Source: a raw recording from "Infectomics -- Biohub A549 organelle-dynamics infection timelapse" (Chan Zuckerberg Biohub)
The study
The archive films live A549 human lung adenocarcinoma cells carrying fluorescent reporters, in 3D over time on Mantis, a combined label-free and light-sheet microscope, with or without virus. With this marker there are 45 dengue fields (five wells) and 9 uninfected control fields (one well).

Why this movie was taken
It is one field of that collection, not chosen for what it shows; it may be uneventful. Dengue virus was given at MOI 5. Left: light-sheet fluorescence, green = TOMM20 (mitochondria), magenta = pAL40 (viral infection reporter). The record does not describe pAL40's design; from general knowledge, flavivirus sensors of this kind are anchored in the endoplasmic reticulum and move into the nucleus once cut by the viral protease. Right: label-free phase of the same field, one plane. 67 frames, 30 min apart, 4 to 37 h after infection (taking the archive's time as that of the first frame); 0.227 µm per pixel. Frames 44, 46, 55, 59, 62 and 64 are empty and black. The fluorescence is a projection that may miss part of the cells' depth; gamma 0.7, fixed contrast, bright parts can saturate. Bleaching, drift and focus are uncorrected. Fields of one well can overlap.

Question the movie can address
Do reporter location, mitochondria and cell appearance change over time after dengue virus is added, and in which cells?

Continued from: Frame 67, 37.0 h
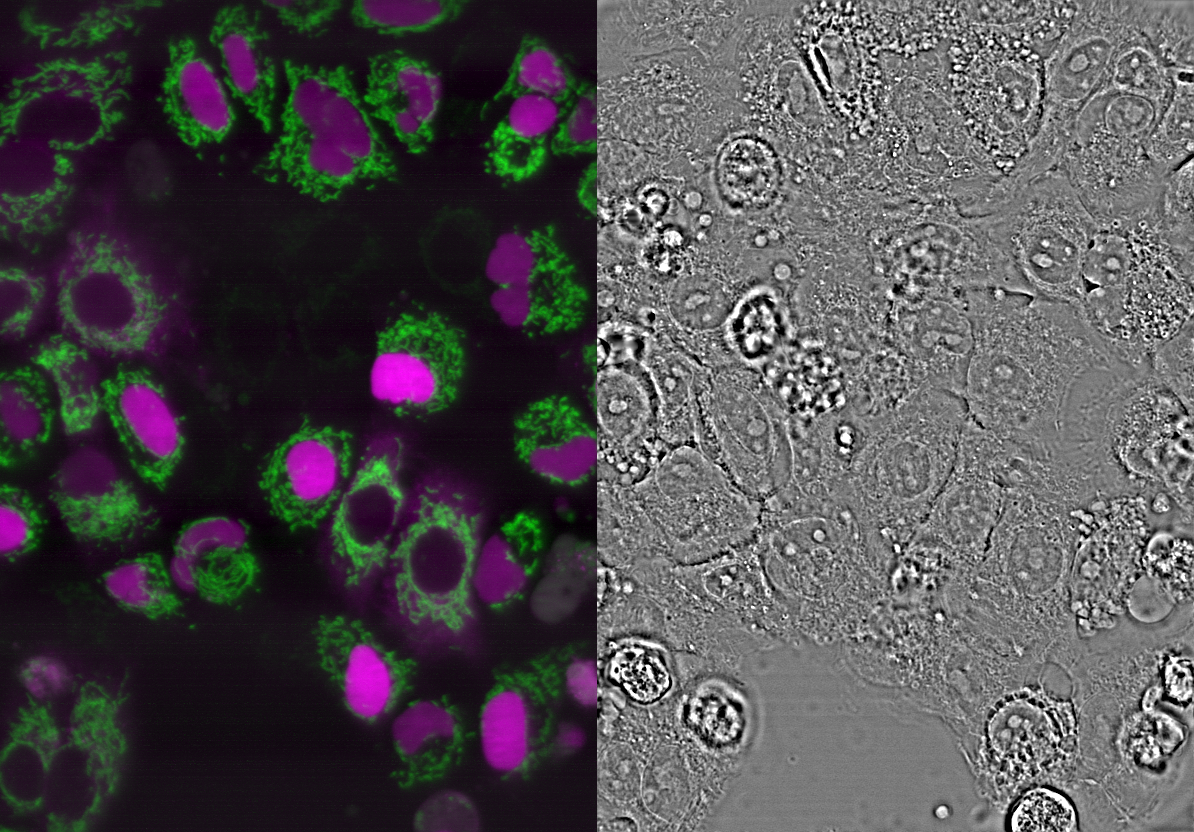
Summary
Dengue copies its RNA on ER membranes, where its NS2B-NS3 protease cuts the viral polyprotein. If pAL40 works like similar sensors (PMC9640912), cutting also releases it from the ER into the nucleus. At 4 h pAL40 lay mostly in juxtanuclear clumps over a faint nuclear haze. The first candidate nucleus began to brighten at about 6.5 h and was clear by 8 h, and many followed cell by cell by 11–15 h. Positive cells kept dividing: pAL40 dispersed at mitosis and refilled daughter nuclei, often within half an hour. From about 14 h in single cells, and in many by 16.5 h, positive nuclei became notched, lobed or crescent-shaped against dense mitochondrial masses, probably pushed by perinuclear organelles or cytoskeleton. The first clearly positive cell to die was at the left edge at 24 h, blebbing within half an hour; the binucleate cell followed by 27 h. More deaths came through 37 h, usually abrupt losses of the TOMM20 network and nuclear pAL40 that suggest apoptosis, some with later lysis. Several cells with dark nuclei divided or persisted with tubular mitochondria, so the sheet ended as a mixture of dead, infected-looking and apparently spared cells.

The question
Largely yes. Reporter location clearly changes in many but not all cells: compare 4 h with 11–13 h. Two uninfected control fields show no comparable nuclear filling and only isolated deaths, while a second dengue well shows both, so infection rather than leakage or imaging is the likely cause. Dark cells that divided at 14–14.5 h and 22–24 h had dark daughters, whereas positive daughters refilled, so mitosis alone does not load pAL40 into nuclei. Nuclear deformation (14–24 h) and most followed deaths (24–37 h) occur in cells already positive. Mitochondria gather beside bent nuclei and fragment at death, but chunkier networks are not a consistent infection sign: some positive cells look threadlike at 30.5 h, and field-wide mitochondrial length is no shorter than in controls at 20 h. Weak expressers cannot be classified, one dying body at the top edge had almost no reporter, and no viral stain confirms infection in any one cell. Both channels dim together between 26 and 27.5 h in controls too, so that step is instrumental.

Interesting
1. Dark-nucleus cells persist among positive neighbours. The lower stacked cell divided at 22–24 h, and both daughters still excluded pAL40 at 37 h; dark-nucleus cells at lower left, probably the daughters born at about 14.5 h, also outlived the very bright pair beside them. At a truly effective MOI of 5, under 1% of cells should escape by chance, so low effective dose, poor entry or antiviral defence are possible. I am confident they stay dark, not that they are uninfected. Viral RNA and NS3 staining, with an interferon-signalling inhibitor, would test this.

2. Nuclear bending returns after mitosis. A daughter of a deformed cell had a bent nucleus again by 21.5–22 h, which favours a lasting cytoplasmic force. Perinuclear ER factories are one candidate; in Zika-infected cells they move toward the nucleus without needing microtubules or actin (PMC10754076). Vimentin is another. I am moderately confident of the link to pAL40 and unsure of the source; in two sister cells faulty division may also contribute. ER, lamin and vimentin markers, plus cytoskeletal drugs, would separate the candidates.

3. Neither pAL40 brightness nor vacuolation predicts death. Some of the brightest cells outlive dimmer ones, and two cells lost rings of perinuclear vacuoles at about 28–30 h and lived on for hours, one of them while its partner died. Death may depend on stress tolerance or time since infection rather than protease activity. Confidence is low, because reporter expression varies. Lineage tracking across fields, an expression reference and a caspase sensor could test it.

